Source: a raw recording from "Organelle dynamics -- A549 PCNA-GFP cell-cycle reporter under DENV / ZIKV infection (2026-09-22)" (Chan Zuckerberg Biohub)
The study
Live A549 human lung adenocarcinoma cells, with PCNA endogenously tagged with GFP, were left uninfected or infected with Dengue or Zika virus at MOI 5 (70,000 cells seeded per well). They were imaged in 3D on the mantis correlative label-free and light-sheet microscope. The collection has 28 fields per condition, one well each.

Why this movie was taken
It is one uninfected control field (well C2), for comparison with the infected wells, and was not chosen for what it shows. Left: PCNA-GFP fluorescence (white), a cell-cycle reporter that marks DNA replication foci in S phase. Right: label-free phase of the same field, one plane. There are 91 frames, 30 min apart, from 3 to 48 h after the other wells were infected; 0.227 µm per pixel. Fluorescence is a projection that may not span the cells' whole depth, reduced in size and shown at gamma 0.55 with fixed contrast; the brightest parts can saturate. Bleaching, drift and focus were not corrected. No channel reports infection, and the virtual-stain channels are not shown. Fields of one well can overlap, so they are not independent replicates.

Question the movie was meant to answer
How do the PCNA signal and the cells' appearance behave over about two days without virus?

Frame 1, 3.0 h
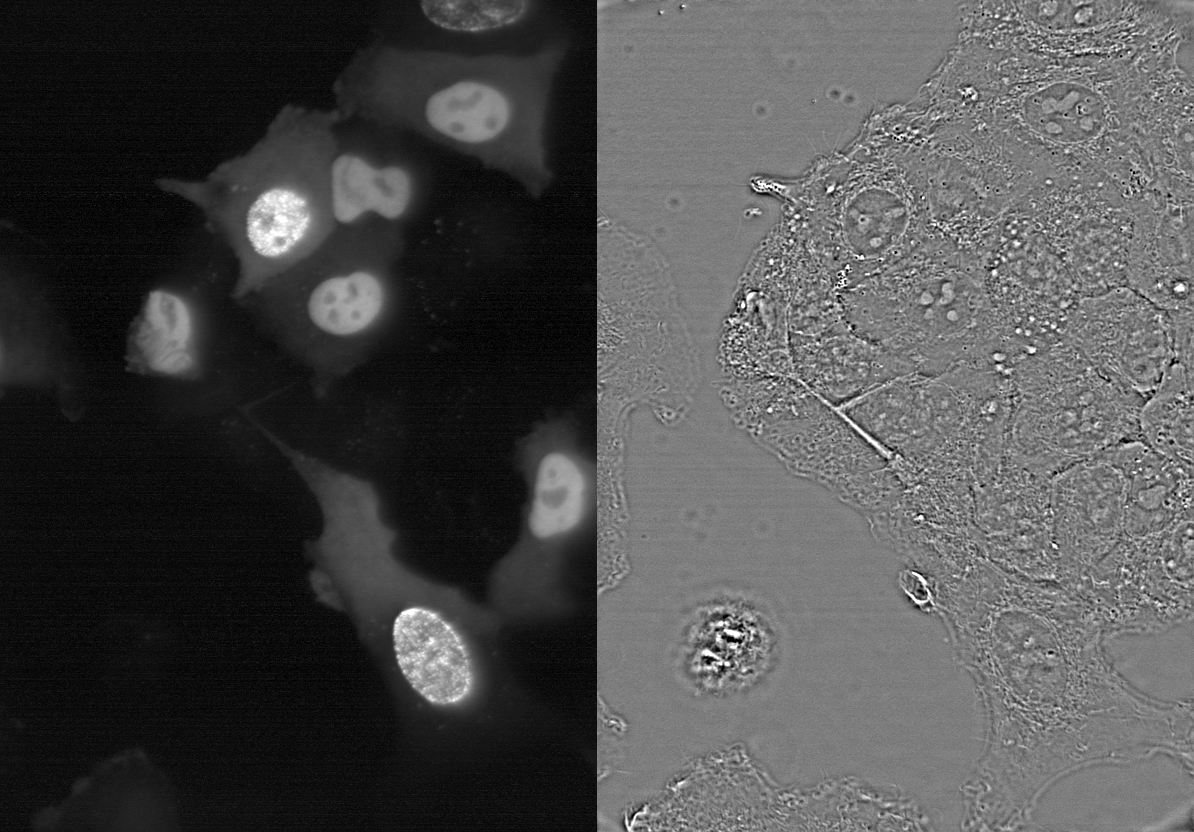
These are A549 lung adenocarcinoma cells, an epithelial line, growing as a spread island with a free edge facing bare substrate. PCNA is the trimeric sliding clamp that tethers DNA polymerases and recruits repair and replication factors. In G1 and G2 it is mostly diffuse in the nucleoplasm and excluded from nucleoli; in S phase it loads at replication sites and gathers into foci whose pattern shifts from early to late S. After nuclear envelope breakdown it spreads through the rounded mitotic cell. This uninfected well should show how that cycle, along with cell movement and death, runs without virus.

The population is asynchronous now. The upper cell near the island's edge and a lower cell at the foot of a long, drawn-out process are replicating DNA, since PCNA is granular in both nuclei; the nucleus at the top border also looks speckled. Whether the process and the broad body attached to it belong to that lower cell or to a neighbour is not clear from one frame. Several neighbours hold smooth PCNA with dark nucleoli, matching the nucleoli in phase, so they are in G1 or G2, which one frame cannot separate. One has a deeply indented nucleus, and a small edge cell has a creased one. Many nuclei visible in phase show little PCNA-GFP, probably because those cells are untagged, or are quiescent with little PCNA. A rounded, PCNA-dark body lies off the island, possibly a dying or loosely attached cell.

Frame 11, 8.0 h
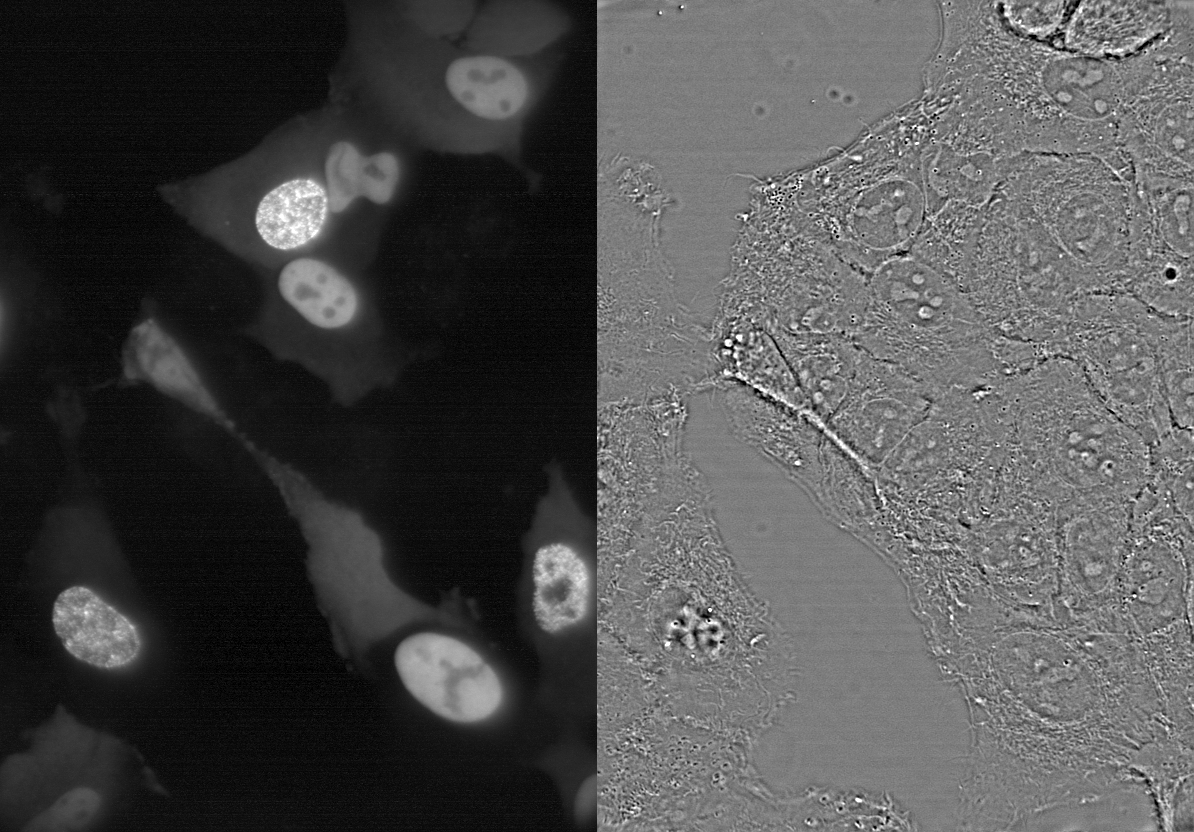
Three cells now reveal their place in the cycle. The lower replicating cell finishes: its PCNA foci coarsen to a few large spots by 6.5 h, typical of late-replicating heterochromatin, then disperse by 7.0 h as clamps unload and the cell enters G2. The right-edge cell does the opposite. Its smooth nucleus gains foci by 5.5 h, so it was in G1 and has started S phase. The speckled cell at the top border becomes smooth by 5.5 h, and by 8.0 h two rounded bodies with diffuse PCNA lie there, probably its daughters after a short G2. The upper edge cell is still replicating after at least 5 h.

A replicating cell has crawled into the gap, extending a protrusion toward the island. The rounded body now overlies its nucleus, so it is probably debris carried or engulfed. The creased cell is drawn out along the long process toward the broad body, which shows no nucleus of its own and has a distinct border against the lower cell. One cell is therefore probably being stretched along the island's edge, and its nuclear PCNA contrast weakens as it elongates.

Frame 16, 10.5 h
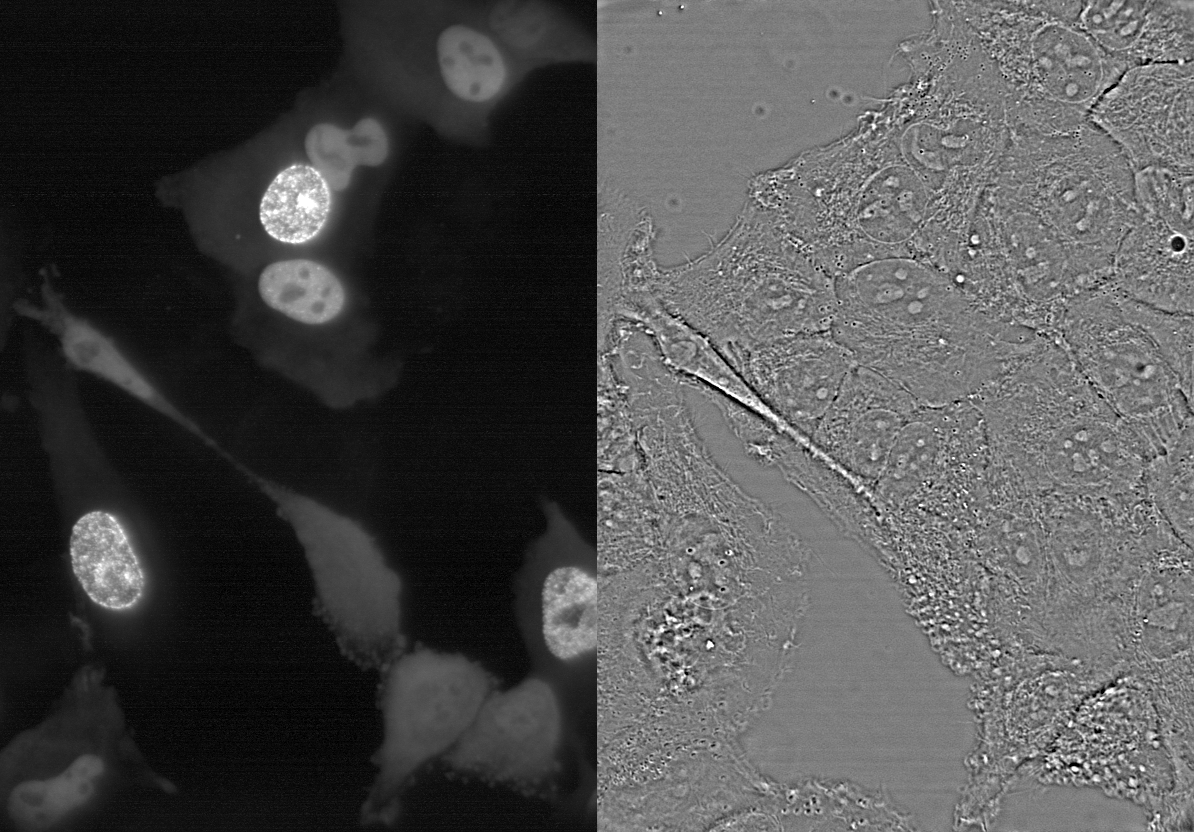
The cell that finished S phase at about 7.0 h now divides, after a G2 of roughly two hours. By 9.0 h its PCNA loses the dark nucleolar gaps and dims as the cytoplasm brightens, consistent with nucleoli dissolving and the envelope starting to fail in late prophase. At 9.5 h it is round, with PCNA throughout and retraction fibres holding its former footprint. Two daughters are present by 10.0 h and respreading by 10.5 h, their nuclei only slightly above cytoplasm, so PCNA re-import is probably just starting.

Its rounding leaves the long process and broad body in place, still joined to the creased cell, which supports a single cell stretching along the island's edge, with its nucleus at one end and an anucleate body at the other.

The upper edge cell's foci merge into larger patches after at least 7.5 h of replication, suggesting late S. The crawling cell's foci now line the nuclear rim, a mid-S pattern. The flattened cells at the top border support the division inferred there.

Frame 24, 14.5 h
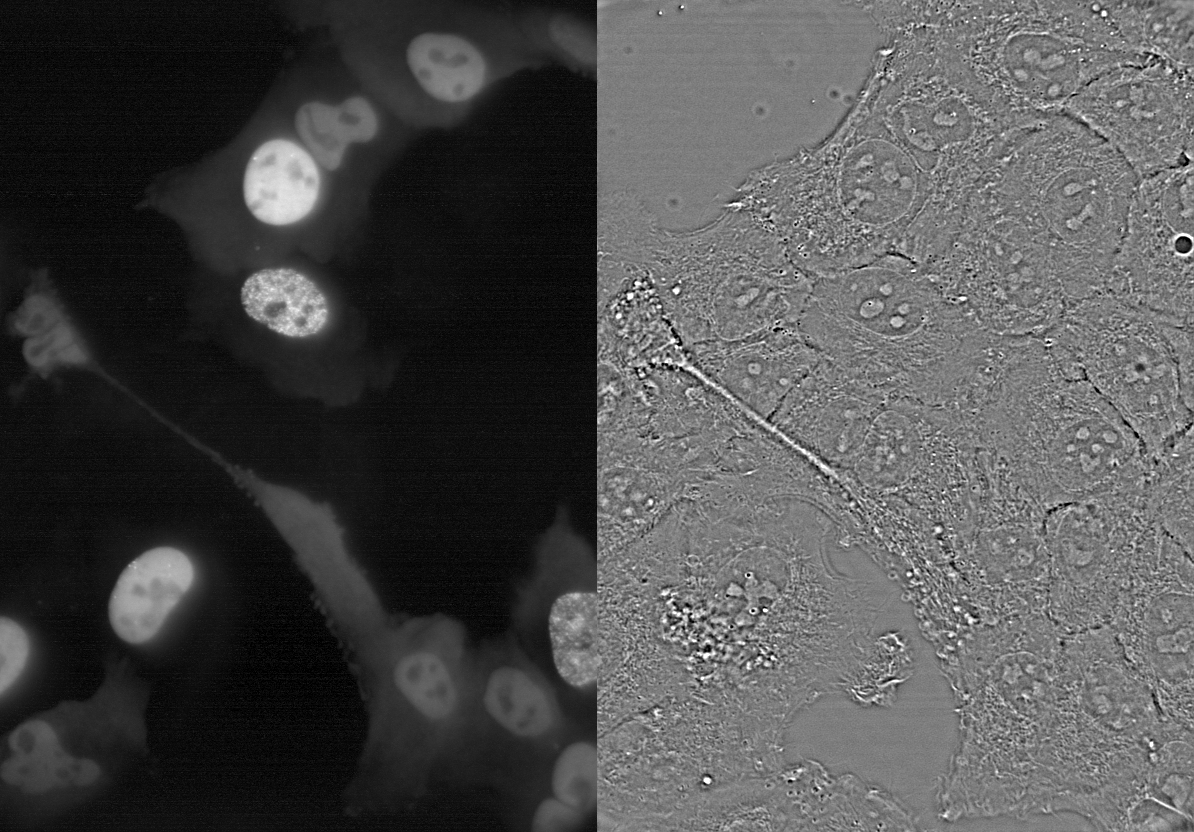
Two cells finish replicating and another starts. The upper edge cell's foci stay coarse through 13.5 h and only a few spots remain at 14.0 h, so its S phase lasted at least 10.5 h. The crawling cell's rim-lining foci condense into a few large spots by 14.0 h, then disperse by 14.5 h as the last forks finish and clamps unload. Both nuclei stay bright and smooth with dark nucleoli, as expected in G2. The cell below the upper one shows a few faint foci at 10.5 h and is fully granular by 11.0 h, so its earlier smooth state was G1; the right-edge cell is still replicating after about 9 h.

The two daughters flatten. Their nuclei and dark nucleoli are already visible at 11.0 h, and nuclear signal rises from about twice the cytoplasm at 12.0 h to about three times at 14.5 h. Import therefore begins within an hour and the contrast builds for hours, helped partly by the cells thinning.

The stretched cell's nucleus is now deeply folded in a shortened, compact cell body, perhaps because tension has slackened. Granular debris stays beside the crawling cell's nucleus as it moves, compatible with uptake or simple adhesion, while the cell's front spreads into the gap.

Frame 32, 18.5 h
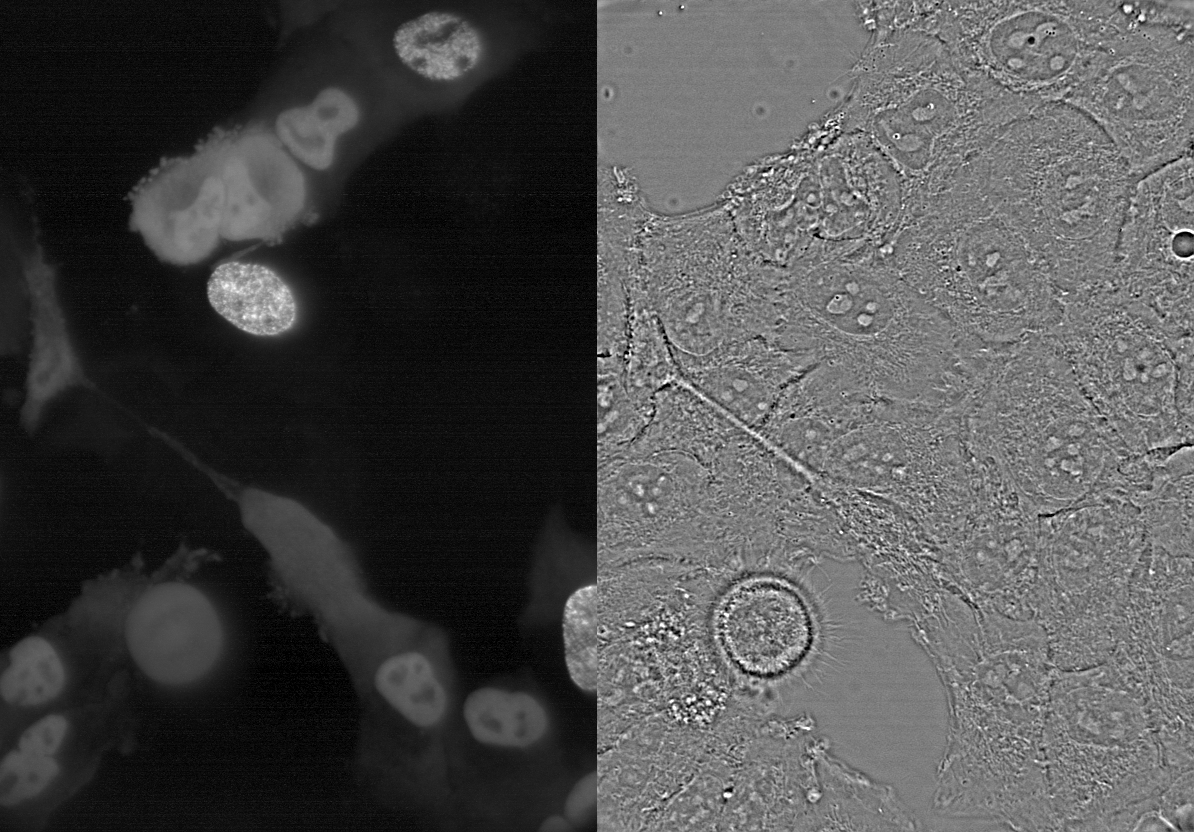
The two cells that finished replicating at about 14 h both enter mitosis, after G2 phases of roughly two and three and a half hours. The upper edge cell is round by 16.0 h and has cleaved by 16.5 h; its daughters respread, and by 18.0 h irregular nuclei stand modestly above the cytoplasm, so PCNA re-import is again gradual. The crawling cell keeps nuclear PCNA through 17.5 h. By 18.0 h PCNA fills the still-flat cell, so the envelope breaks down before full rounding, and by 18.5 h it is a sphere on retraction fibres. The dimming largely reflects PCNA spreading through more volume. A tagged cell at the left border also loses its nuclear PCNA by 15.5 h and shows a re-formed nucleus by 16.0 h, so it has probably divided at the border.

The compact clump of granules stays outside the crawling cell's sphere, against the left-border cell, so it was probably on the surface or in that neighbour and not engulfed by the crawling cell.

The smooth top cell develops foci by 16.0 h, so it was in G1. The cell below the new daughters and the right-edge cell still replicate, after at least 7.5 and 13 h. The stretched cell's nuclear end lengthens as its tether thins, still continuous in phase.

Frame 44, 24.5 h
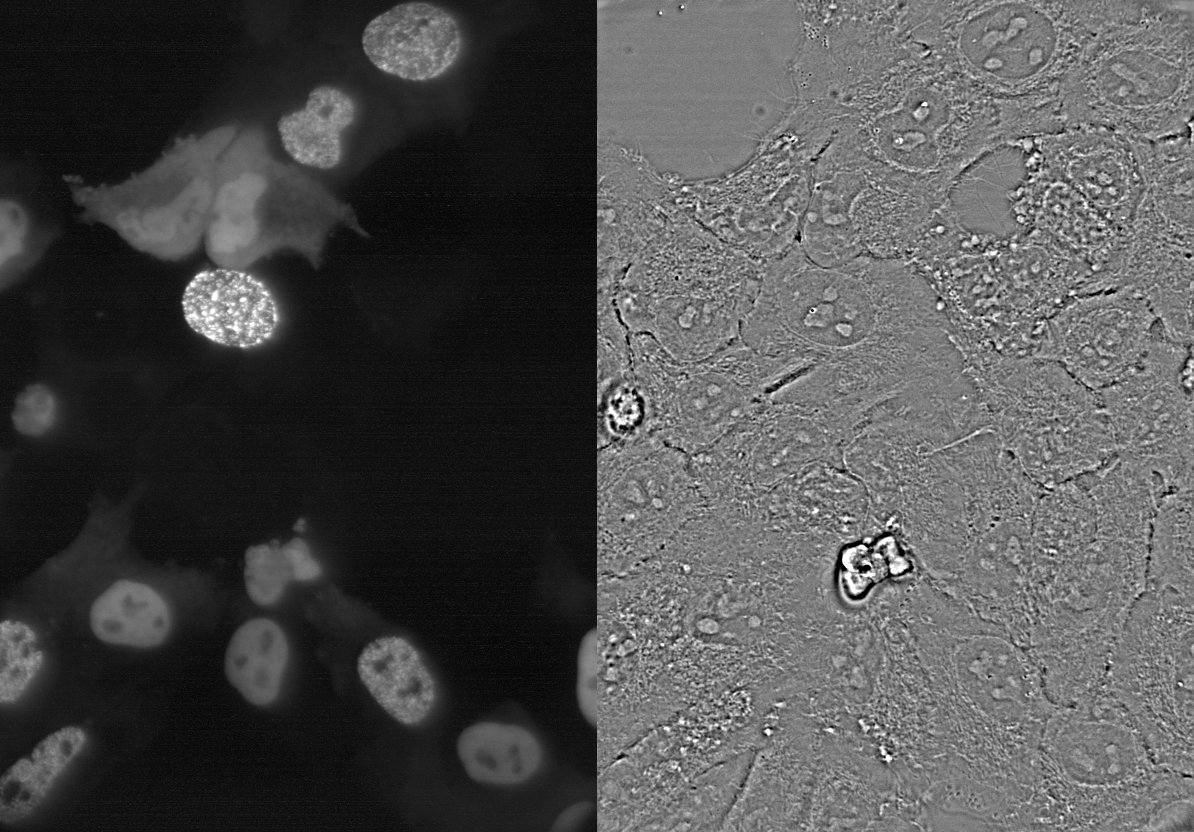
The stretched cell dies. Its nuclear end and anucleate body stay joined by a thinning tether through 22.5 h. At 23.0 h the tether breaks into beads while both ends bleb vigorously in the same frame, and by 23.5 h both have shrivelled and become refractile. Such simultaneous blebbing suggests one death programme across shared cytoplasm, probably apoptosis, although tether rupture within that half hour could have come first. An untagged neighbour rounds for mitosis beside the body at 22.5 h; whether it strained the tether is unknown.

The crawling cell has divided by 19.0 h, and its daughters' nuclei already stand out, with nucleoli by 20.0 h, so PCNA re-import can be fast. The upper edge daughters still hold much cytoplasmic PCNA eight hours after cleavage, perhaps from a faulty envelope, or because their mother was the most PCNA-rich mitotic cell so far.

S phase starts in the indented nucleus by 19.0 h, in one of the sisters born at 10.0 h by 20.0 h (its sister stays smooth), and in the two lower-left cells by 20.5 and 21.5 h. The right-edge cell's foci vanish by 24.5 h, an S phase near 19 h. A left-border cell is a mitotic sphere at 19.0 h.

PCNA-dark cells round up, then appear as small, respreading pairs at 23.5 h, so at least some are cycling but untagged, not quiescent.

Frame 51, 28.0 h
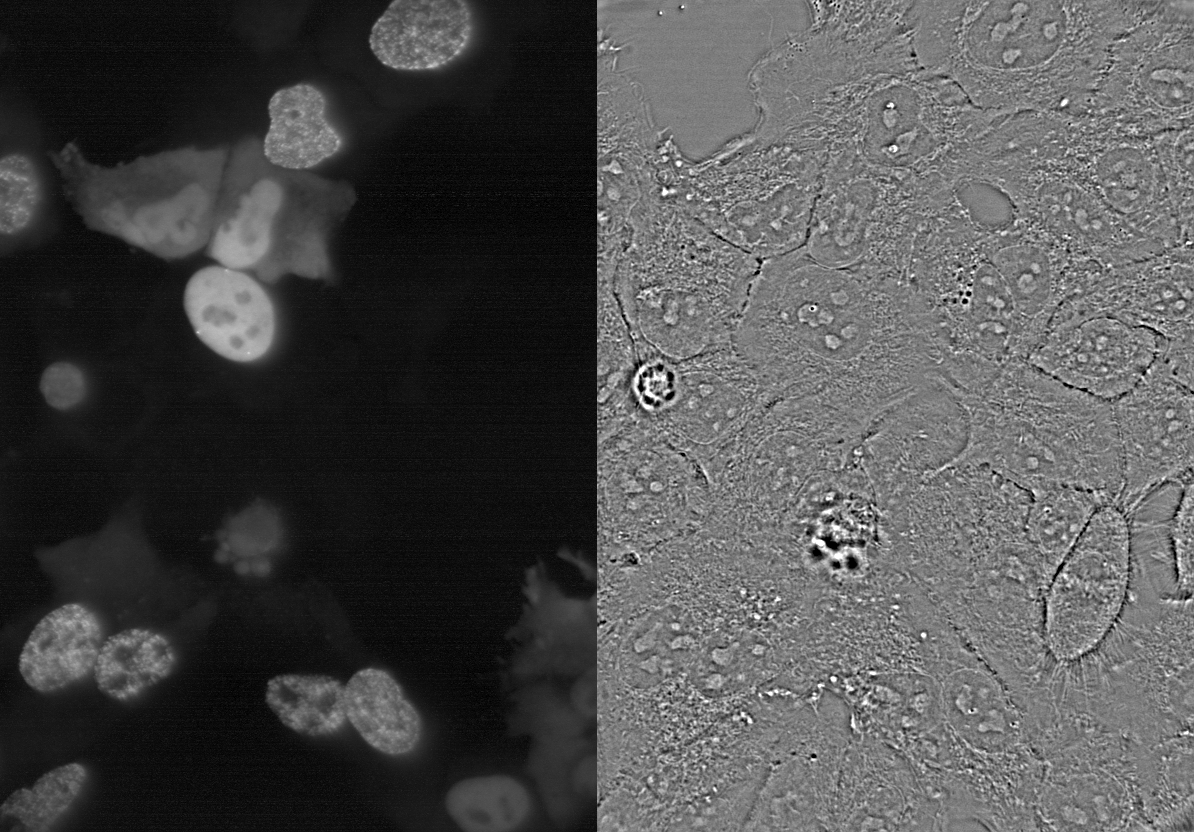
Two neighbouring cells fire their first visible replication forks almost together: both nuclei are smooth at 27.0 h and granular by 27.5 h. They are the crawling cell's daughters, born by 19.0 h, so their G1 lasted about 8.5 h, as if they inherited similar licensing and cyclin/CDK states. Sisters need not agree, however: of the pair born at 10.0 h, one has replicated since 20.0 h while the other is still smooth. The left-edge nucleus also becomes granular by 28.0 h.

The cell below the upper edge daughters finishes replicating. Its foci condense to a few large spots by 27.0 h and nearly vanish by 27.5 h, an S phase of roughly 16.5 h. Above it, one daughter's nucleus now stands out more strongly, so import is slow rather than absent.

The right-edge cell divides after a G2 near two hours: its smooth nucleus gives way to a PCNA-filled sphere on retraction fibres at 26.5 h, then to ragged, respreading cytoplasm at 27.0 h with a faint nucleus by 28.0 h; any second daughter lies beyond the border.

Both dead remnants round up by 26.0 h. The central one fragments and dims from 27.5 h, losing refractility, probably as its membrane fails in secondary necrosis. An untagged cell retracts on fibres at 28.0 h, probably entering mitosis, while neighbours narrow the small gap. Dark droplets are now distinct beside the nucleus of another untagged cell.

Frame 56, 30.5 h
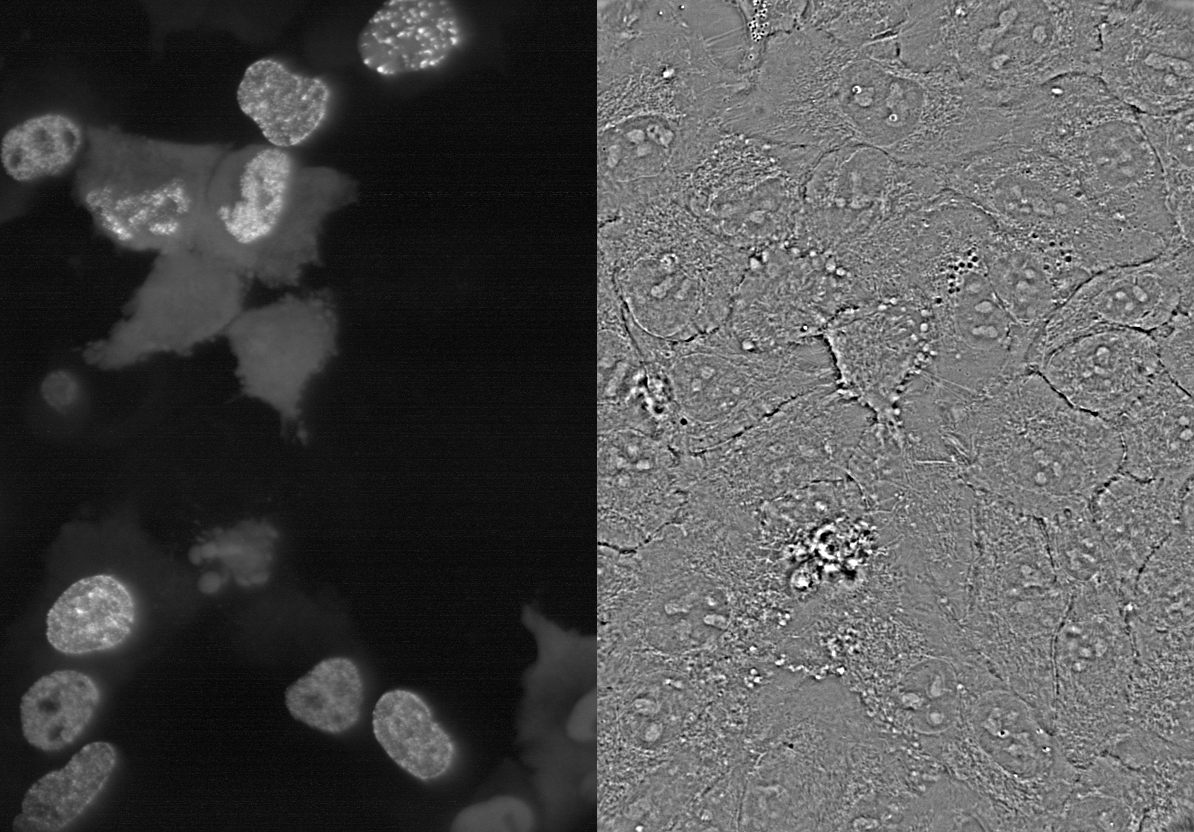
Both upper edge daughters now start replicating despite their abundant cytoplasmic PCNA. One nucleus fills with foci between 28.5 and 29.0 h, its sister between 30.0 and 30.5 h, about 12.5 and 14 h after cleavage. If a faulty envelope holds PCNA outside, it is still functional enough for licensing and origin firing, provided this is S phase. Repair foci are possible, but such abrupt, nucleus-wide loading favours replication. In the lobed sister, PCNA between foci is barely above cytoplasm, suggesting a soluble pool that is depleted or leaking while chromatin-bound clamps remain.

The cell below them divides after roughly two hours of G2: nuclear at 29.5 h, PCNA cell-wide on retraction fibres at 30.0 h, two respreading daughters by 30.5 h. The topmost nucleus advances toward late S as its foci coarsen. The slower sister of the 10.0 h pair is still smooth at 30.5 h, a G1 already beyond 20 h.

The respreading right-edge cell keeps its re-formed nucleus, consistent with a completed mitosis there. The left dead remnant loses refractility and PCNA by 29.5 h, probably membrane failure, and spreading neighbours close the bare gaps.

